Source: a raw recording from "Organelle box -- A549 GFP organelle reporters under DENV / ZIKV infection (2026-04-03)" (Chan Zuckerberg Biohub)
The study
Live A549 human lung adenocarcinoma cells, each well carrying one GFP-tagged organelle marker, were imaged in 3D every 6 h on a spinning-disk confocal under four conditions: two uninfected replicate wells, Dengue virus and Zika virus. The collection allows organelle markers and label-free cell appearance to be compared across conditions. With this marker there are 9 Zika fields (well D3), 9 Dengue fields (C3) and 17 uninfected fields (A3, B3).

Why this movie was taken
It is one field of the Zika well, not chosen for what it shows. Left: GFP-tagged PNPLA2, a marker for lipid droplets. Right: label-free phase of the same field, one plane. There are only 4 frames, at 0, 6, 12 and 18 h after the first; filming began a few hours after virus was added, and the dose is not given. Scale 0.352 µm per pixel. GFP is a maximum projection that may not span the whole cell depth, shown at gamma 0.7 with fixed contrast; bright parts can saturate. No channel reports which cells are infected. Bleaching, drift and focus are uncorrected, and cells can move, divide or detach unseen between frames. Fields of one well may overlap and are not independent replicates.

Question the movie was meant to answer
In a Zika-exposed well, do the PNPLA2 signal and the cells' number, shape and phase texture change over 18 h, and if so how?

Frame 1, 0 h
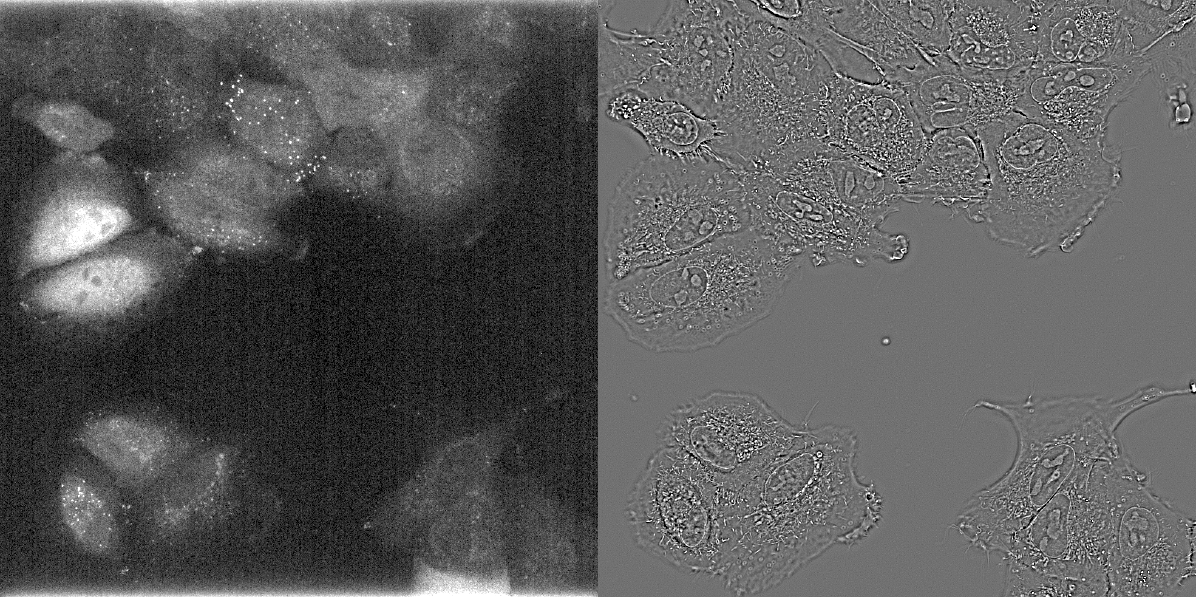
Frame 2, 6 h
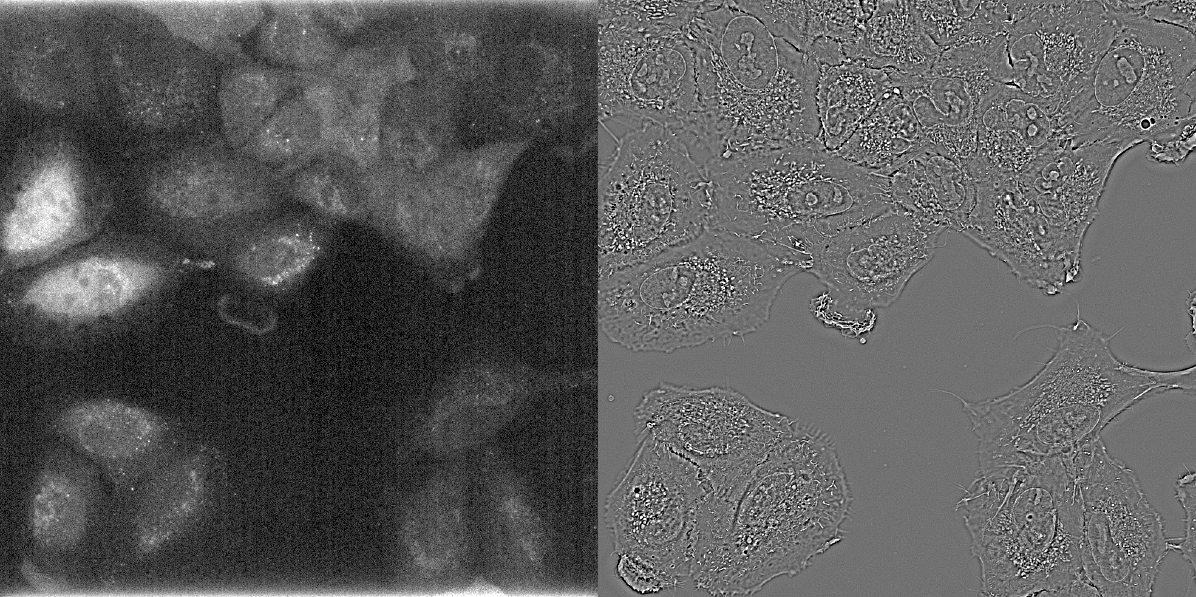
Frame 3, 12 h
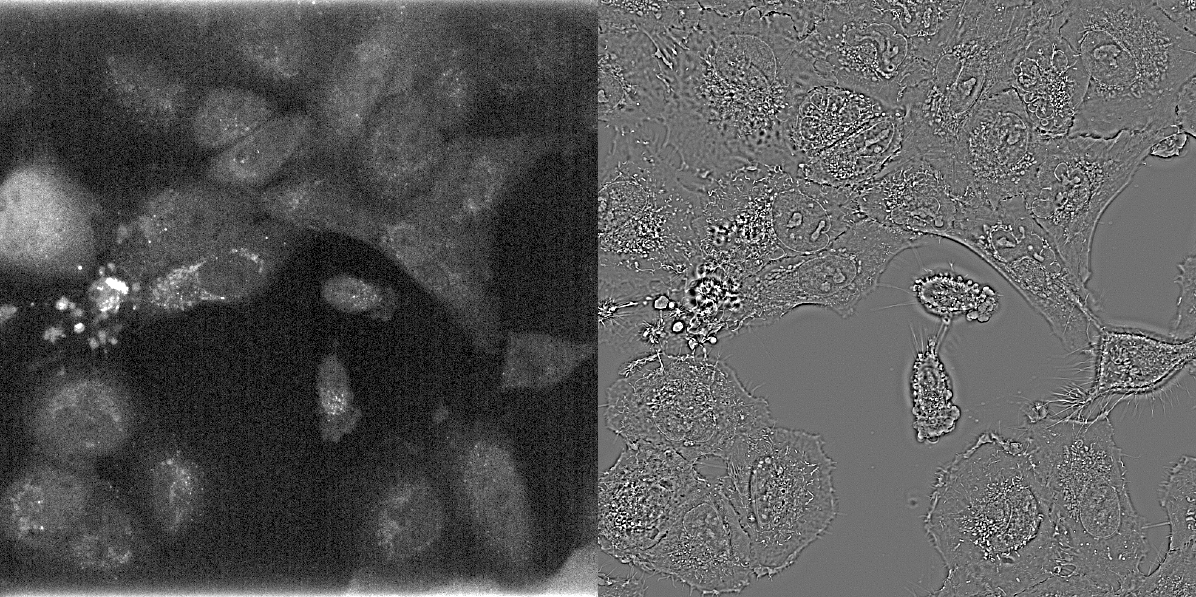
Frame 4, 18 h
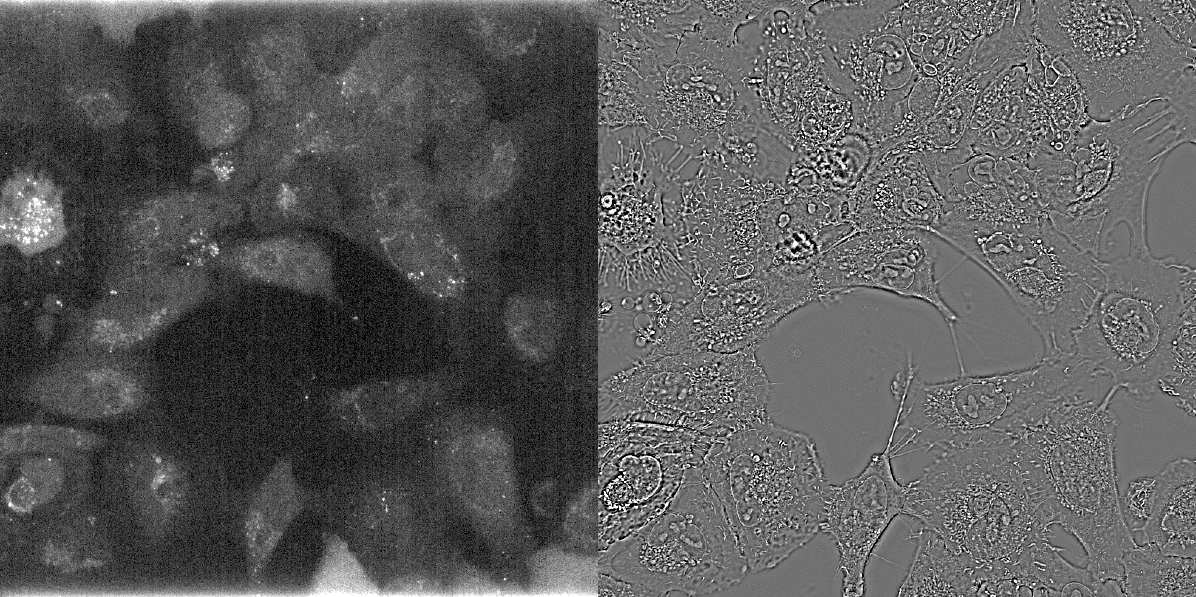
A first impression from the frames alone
Diffuse PNPLA2 becomes punctate as each strong expresser declines. Seen: both cells are almost uniformly diffuse at 0 h. The lower one gains a perinuclear crescent with a few puncta at 6 h and is replaced by PNPLA2-rich refractile fragments at 12 h. The upper one is still diffuse at 12 h, then at 18 h is contracted and packed with coarse puncta. The earlier comparison found strong expressers in two uninfected fields still spread and mostly diffuse. Known: PNPLA2 docks on droplets, and stressed or dying cells can build droplets. Inference: a cell with abundant undocked lipase could report new droplet surface as a redistribution of signal. Aggregates, lysosomal capture or simple condensation could give the same picture. Six-hour gaps do not show whether puncta come before contraction.

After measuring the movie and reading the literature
Two bright cells turn grainy as they collapse
In one field of a Zika-exposed well, two cells evenly filled with a fat-droplet enzyme were later seen contracted or in pieces with the enzyme in bright grains, but dimmer collapsing cells show the same grains, some living cells are equally grainy, and neither the cause nor the order of events can be read from four frames.

First, what is missing: no lipid, death or viral stain, no GFP-alone control and no dying uninfected cell. Cause and mechanism are therefore untested.

PNPLA2 is a lipase of lipid-droplet surfaces that can also be spread through the cell. At the places of 2 of 2 chosen strong expressers in this field, smooth signal at 0 h ends as coarse grains. The lower cell has a faint one-sided crescent at 6 h, and at 12 h blebs and bright fragments occupy its place; puncta fraction 0.006, 0.018, 0.25. The fragments are assigned to it by inference. The upper cell at 18 h is contracted, with retraction fibres; puncta fraction rises from 0.009 to 0.072. Its 12 h image is soft: four pixels of blur on its 18 h image gives the 12 h texture, so 'still diffuse at 12 h' cannot be claimed.

Several results limit this. Spot numbers at a low threshold do not rise. Two measures miss the crescent. Living cells in this field are equally textured at 0 h. The fall in haze may be general dimming: uninfected strong cells lose about as much.

The exact event repeats in 0 of 5 other movies. No strong region in the uninfected or Dengue fields (43 region-frames, repeated cells, some merged) reaches relative spot SD 0.13; the maximum is 0.122. Two weak cells in Zika field 4 also become coarse-punctate while collapsing, so strong expression is not needed. Zika field 2 has two clusters in refractile areas at 18 h, one possibly over a neighbour. Yet bright clusters are as frequent without Zika, about 8 per field, and contracted uninfected cells carry them. One contracted uninfected cell stays diffuse.

Could the processing make it? Partly. Maximum projection stacks granules when a cell shortens and thickens, and may miss planes; soft focus can hide them; clipping flattens 0 h. Six-hour sampling cannot order puncta and contraction. The 18 h grains themselves are too strong for noise.

My reading, about even odds, is that granular PNPLA2 becomes coarse and conspicuous in collapsing cells at any expression level. New droplets, packing, aggregates, lysosomes and autofluorescence remain open; phase correlation did not favour droplets.

Nearest paper: droplet build-up in early apoptosis (PMC2364152). Only the PNPLA2-GFP view in Zika-exposed A549 cells is left as new. One-sided Zika clusters in A549 (PMC13288479) are a lead for the crescent, nothing more. The dataset has no paper.

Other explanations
1) New droplets recruit a soluble PNPLA2 pool, the first reader's reading (about 0.2). For: spot strength rises about 2-fold (upper) and 3-4-fold (lower) while haze falls; droplets accumulate in early apoptosis (PMC2364152). Against: no lipid dye; spot number does not rise; weak cells do the same; field-wide dimming.
2) Existing granules packed together by collapse, with projection stacking them (about 0.35, overlaps the best explanation). For: puncta precede collapse in the weak Zika field 4 cell; low-threshold spot numbers are flat. Against: one contracted uninfected moderate-to-strong cell stays diffuse (puncta fraction 0.001).
3) Aggregates, lysosomes, autophagosomes or dead-cell autofluorescence (about 0.25). For: one green channel, no untagged dying cell. Against autofluorescence or scatter from refractility alone: 6 h debris p99 0.26 and an uninfected rounded cell 0.36, against 0.7-1.0 in refractile Zika cells; but neither dim object is shown to be dead.
4) Ordinary reversible change with cell shape (about 0.2). For: contracted punctate uninfected cells.
5) The 6 h crescent is the one-sided Zika replication/ER cluster known in A549 (about 0.15). For: geometry (PMC13288479). Against: perinuclear clusters occur in uninfected cells; weak signal; no viral stain.
6) Focus explains the upper cell's smooth 12 h appearance: plausible by the blur test, not proven.

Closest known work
Nearest opened: PMC2364152 (passages): Fas-treated Jurkat cells gain triacylglycerol as cytoplasmic droplets early in apoptosis. Same: droplet-like granules with death. Differs: Nile Red, no PNPLA2, no virus. What is left as new: only a PNPLA2-GFP view of coarse grains in collapsing Zika-exposed A549 cells, in which neither death nor droplets were stained.
PMC3651531 (search opening only): droplets accumulate before DNA fragmentation in cisplatin-treated DAOY cells.
PMC3669214 (passages): GFP-ATGL (PNPLA2) targets droplets through its C-terminal third. No death or virus.
PMC9667116 (passages): Zika in Huh7 promotes lipophagy, reduces droplet size; ATGL protein unchanged at 24 h.
PMC7381349 (passages): Zika reduces droplet number and volume in Huh7.
PMC9992922 (search opening only): Zika causes droplet accumulation in neural cells.
PMC13288479 (passages): Zika replication vesicles cluster on one side of the nucleus in about 80% of infected A549 cells at 24 h. Similar geometry to the crescent; PNPLA2 not in the passages read.
PMC10754076 (passages): live imaging of Zika-induced perinuclear ER compartments in HeLa.
No paper found following PNPLA2-GFP from diffuse to punctate through collapse of single Zika-exposed cells.

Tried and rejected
Phase correlation for stage drift gave inconsistent shifts between channels, so cells were followed by eye. A conservation test on totals was rejected: clipping, frame-edge cropping, mask dependence and field-wide dimming. Relative spot SD and mid-band texture did not detect the 6 h crescent. Bright clusters as a Zika-only sign failed (25 in 3 Zika, 17 in 2 uninfected fields); the phase-SD cut-off that separates them was post hoc. GFP-phase correlation as a droplet test failed: living uninfected cells gave r 0.24. Not run: a reverse count of all contracted or refractile cells. Folder other5 was listed in a check but was never opened or used.

